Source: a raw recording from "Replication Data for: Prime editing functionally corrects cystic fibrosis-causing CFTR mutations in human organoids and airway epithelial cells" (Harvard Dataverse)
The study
The authors apply prime editing to cystic fibrosis-causing CFTR mutations in human organoids and airway epithelial cells. CFTR function is tested by forskolin-induced swelling: forskolin raises cAMP, which activates functional CFTR channels and drives fluid into the organoid lumen.

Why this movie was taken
It is one of many recordings deposited as example and training data for the authors' organoid-analysis software, DETECTOR; it was not chosen for what it shows. It films living rectal organoids from donor line 242-CF (CFTR N1303K, inferred from file names). Whether this well was edited or otherwise treated is unknown. Grey is low-magnification transmitted light (inferred), with no fluorescent marker; one focal plane, 512 x 512 pixels, pixel size unknown. Forskolin dose and addition time are not recorded; it is normally added at the start. The six frames cover time points 0 to 5 of 0 to 6, but only frames 1, 2 and 6 were deposited; wholly black frames are missing data. There are no timestamps; a 10 min step is inferred (about 0 to 50 min). Contrast is fixed and frames are not registered.

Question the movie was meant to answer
Do the organoids in this well change in size or appearance during the forskolin assay, and if so, which ones and by how much?

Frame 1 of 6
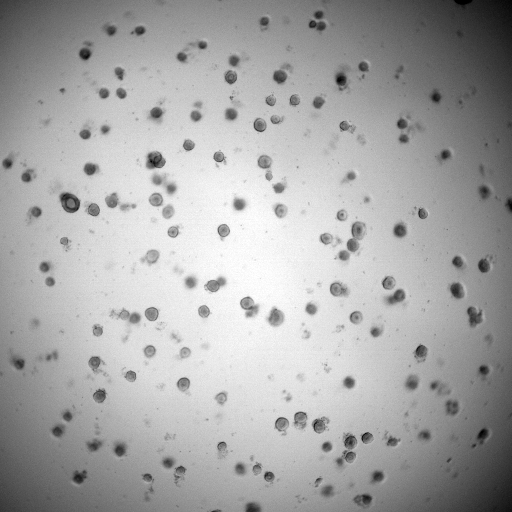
Each small sphere is a rectal organoid, a closed single-layered epithelium grown from one donor's stem cells, probably embedded in a gel (the usual culture method), with its apical membrane facing an enclosed lumen. In working organoids, forskolin stimulates adenylyl cyclase, cAMP rises, and PKA phosphorylates CFTR in the apical membrane. Chloride and bicarbonate then enter the lumen, sodium and water follow, and the trapped fluid stretches the wall outward. N1303K lies in CFTR's second nucleotide-binding domain and is known to impair both folding and channel gating. In other work, untreated organoids pairing N1303K with a null allele did not swell, whereas a partner allele with residual function gave about 25% more area in an hour [PMC10931982]. Swelling here could therefore reflect editing, drugs or the donor's unrecorded second allele, and this well's treatment is unknown.

At this starting point, roughly a hundred organoids are compact and scattered through several depths. Those in focus have a thick wall around, at most, a small pale or dotted centre, so their lumens hold little fluid, as expected where resting CFTR secretion is low. One larger, slightly oval organoid stands apart, its dark, thick epithelium surrounding a clearly open lumen; it may be older or more differentiated, or already secreting. Granular clumps beside some organoids are probably shed or dead cells. This frame sets the baseline size; it cannot yet show a forskolin response.

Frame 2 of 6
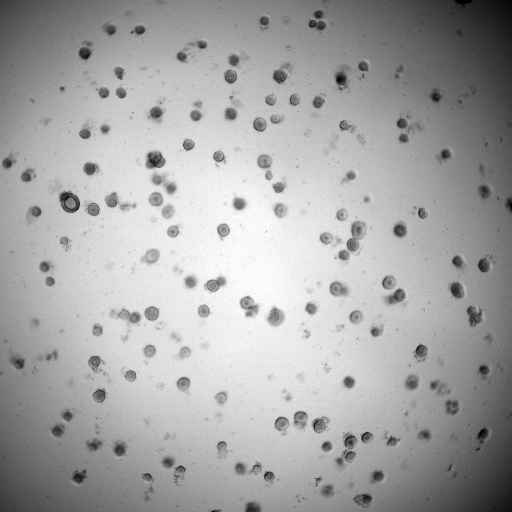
The large open-lumen organoid is probably moving fluid into its lumen. Its cavity looks roughly a fifth wider and its epithelium thinner, yet its outer edge has barely moved. That fits early filling: the lumen is a small part of the organoid's volume, so modest fluid entry can flatten the surrounding cells while enlarging the outline by only a few percent. Secreting cells may also lose some volume themselves as chloride and water leave. CFTR activation by forskolin is the likely trigger if the drug is present, but one organoid cannot establish that. A slight focal shift, which also sharpens the centres of several neighbours, could account for part of the apparent widening.

Most other organoids keep nearly the same diameters, and their small lumens do not clearly expand. One compact organoid below the large one, toward the lower part of the field, is about 4% wider and its dark centre has faded slightly, which could be the start of filling but is near the limit set by focus. There is thus no well-wide swelling over this inferred 10 minutes, consistent with weak N1303K function, although a slow response could still develop.

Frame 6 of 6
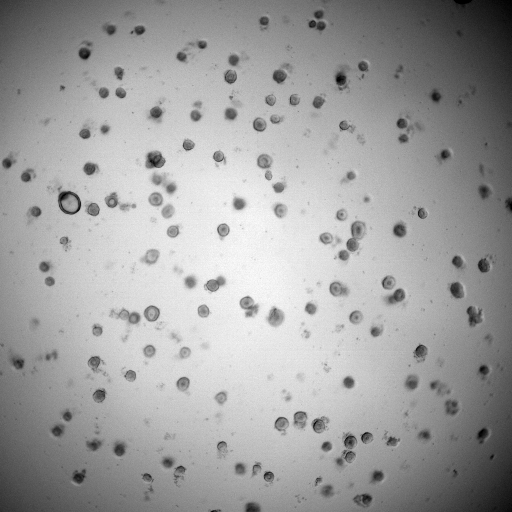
The large organoid is clearly filling with fluid, which supports the earlier reading and makes a focal shift an unlikely main cause. Its lumen is about half again as wide, roughly triple the volume if it is near-spherical, and its outline roughly 15% wider, about a third more area, while the epithelium has thinned by around a third. Estimated tissue volume rises by at most about a quarter, close to the measuring error, so mostly the same cells are being stretched rather than multiplied. One side stays darker, perhaps thicker epithelium, a fold seen obliquely, or an attached clump of cells.

A second organoid, toward the lower part of the field, also fills clearly: its compact body now surrounds an open lumen, and it is about 10% wider, a fifth more area. Weaker changes appear in two others: a small organoid beside the large one shows a clearer lumen with little change in outline, and the out-of-focus one touching the second responder gains a paler centre, which focus could partly explain. Most remain compact.

Such sparse swelling over about 40 minutes could mean that only some organoids carry corrected CFTR; in prime-edited F508del cultures, repaired organoids were rare swellers among non-responders [PMC8356249]. Uneven residual CFTR activity, maturity or other chloride channels could also explain it. The missing frames hide whether filling was steady, and treatment remains unknown.

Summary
Rectal organoids turn ion transport into visible swelling. Forskolin raises cAMP, PKA activates apical CFTR, and anions, followed by sodium and water, enter a sealed lumen. N1303K normally weakens this route, and most organoids here stayed compact.

At 0 min (frame 1) they had thick epithelia and small lumens, apart from one larger organoid whose lumen was already open. By about 10 min (frame 2) its lumen had widened by about a fifth with almost no change in outline. By about 50 min (frame 6) the lumen was roughly 1.8 times its starting width, the outline nearly 20% wider, and the epithelium had been stretched thin. Fluid entry with little change in tissue volume explains this better than growth.

A second organoid, toward the lower part of the field, began compact with no clear lumen and ended with an open one and an outline about 15% wider. A close neighbour of the large organoid opened its lumen at nearly constant outline. CFTR is the likely driver, but the movie does not identify the channel.

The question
The movie answers this partly. Yes, a few organoids change, but most do not measurably. The large open-lumen organoid clearly swells: comparing frames 1 and 6, its projected area rises by about 40%, mostly after frame 2. The organoid in the lower part of the field gains about 30% in area, well beyond the scatter among the others. The large organoid's near neighbour gains a clear lumen with little outline growth, and an out-of-focus organoid touching the second responder may do the same. Among 88 organoids with traceable outlines, the median area change is about 1%, and most lie within 5% of their starting size; out-of-focus organoids could hide small changes.

Frames 3 to 5 are missing, so onset and steadiness are poorly resolved. With no control, treatment record, second CFTR allele or forskolin time, the cause remains unknown.

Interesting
1. The strongest responder stands out from the start by its size, dark wall and open lumen, but the second began compact, so an open lumen at rest does not mark every responder. Either may be a corrected clone, or simply more mature. Rare swelling organoids among non-responders have been seen after prime editing of F508del [PMC8356249]. Confidence in the difference is high, in the cause low. Recover single organoids after imaging and sequence CFTR; repeat with a CFTR inhibitor.

2. Lumens expand before, or without, clear outline growth, in the large organoid by frame 2 and its neighbour by frame 6. Outline area may therefore miss weak secretion, although focus affects small lumens. Confidence is moderate. Measure lumen and tissue volumes separately in three dimensions, with membrane dye and controls without forskolin.

3. The large organoid keeps a dark, thick patch on one side while the rest of its wall thins. This could be a stiffer, crypt-like region, a fold, or cells attached outside. Confidence in the patch is moderate, in its identity low. Confocal imaging with actin, stem-cell and differentiation markers would distinguish these.

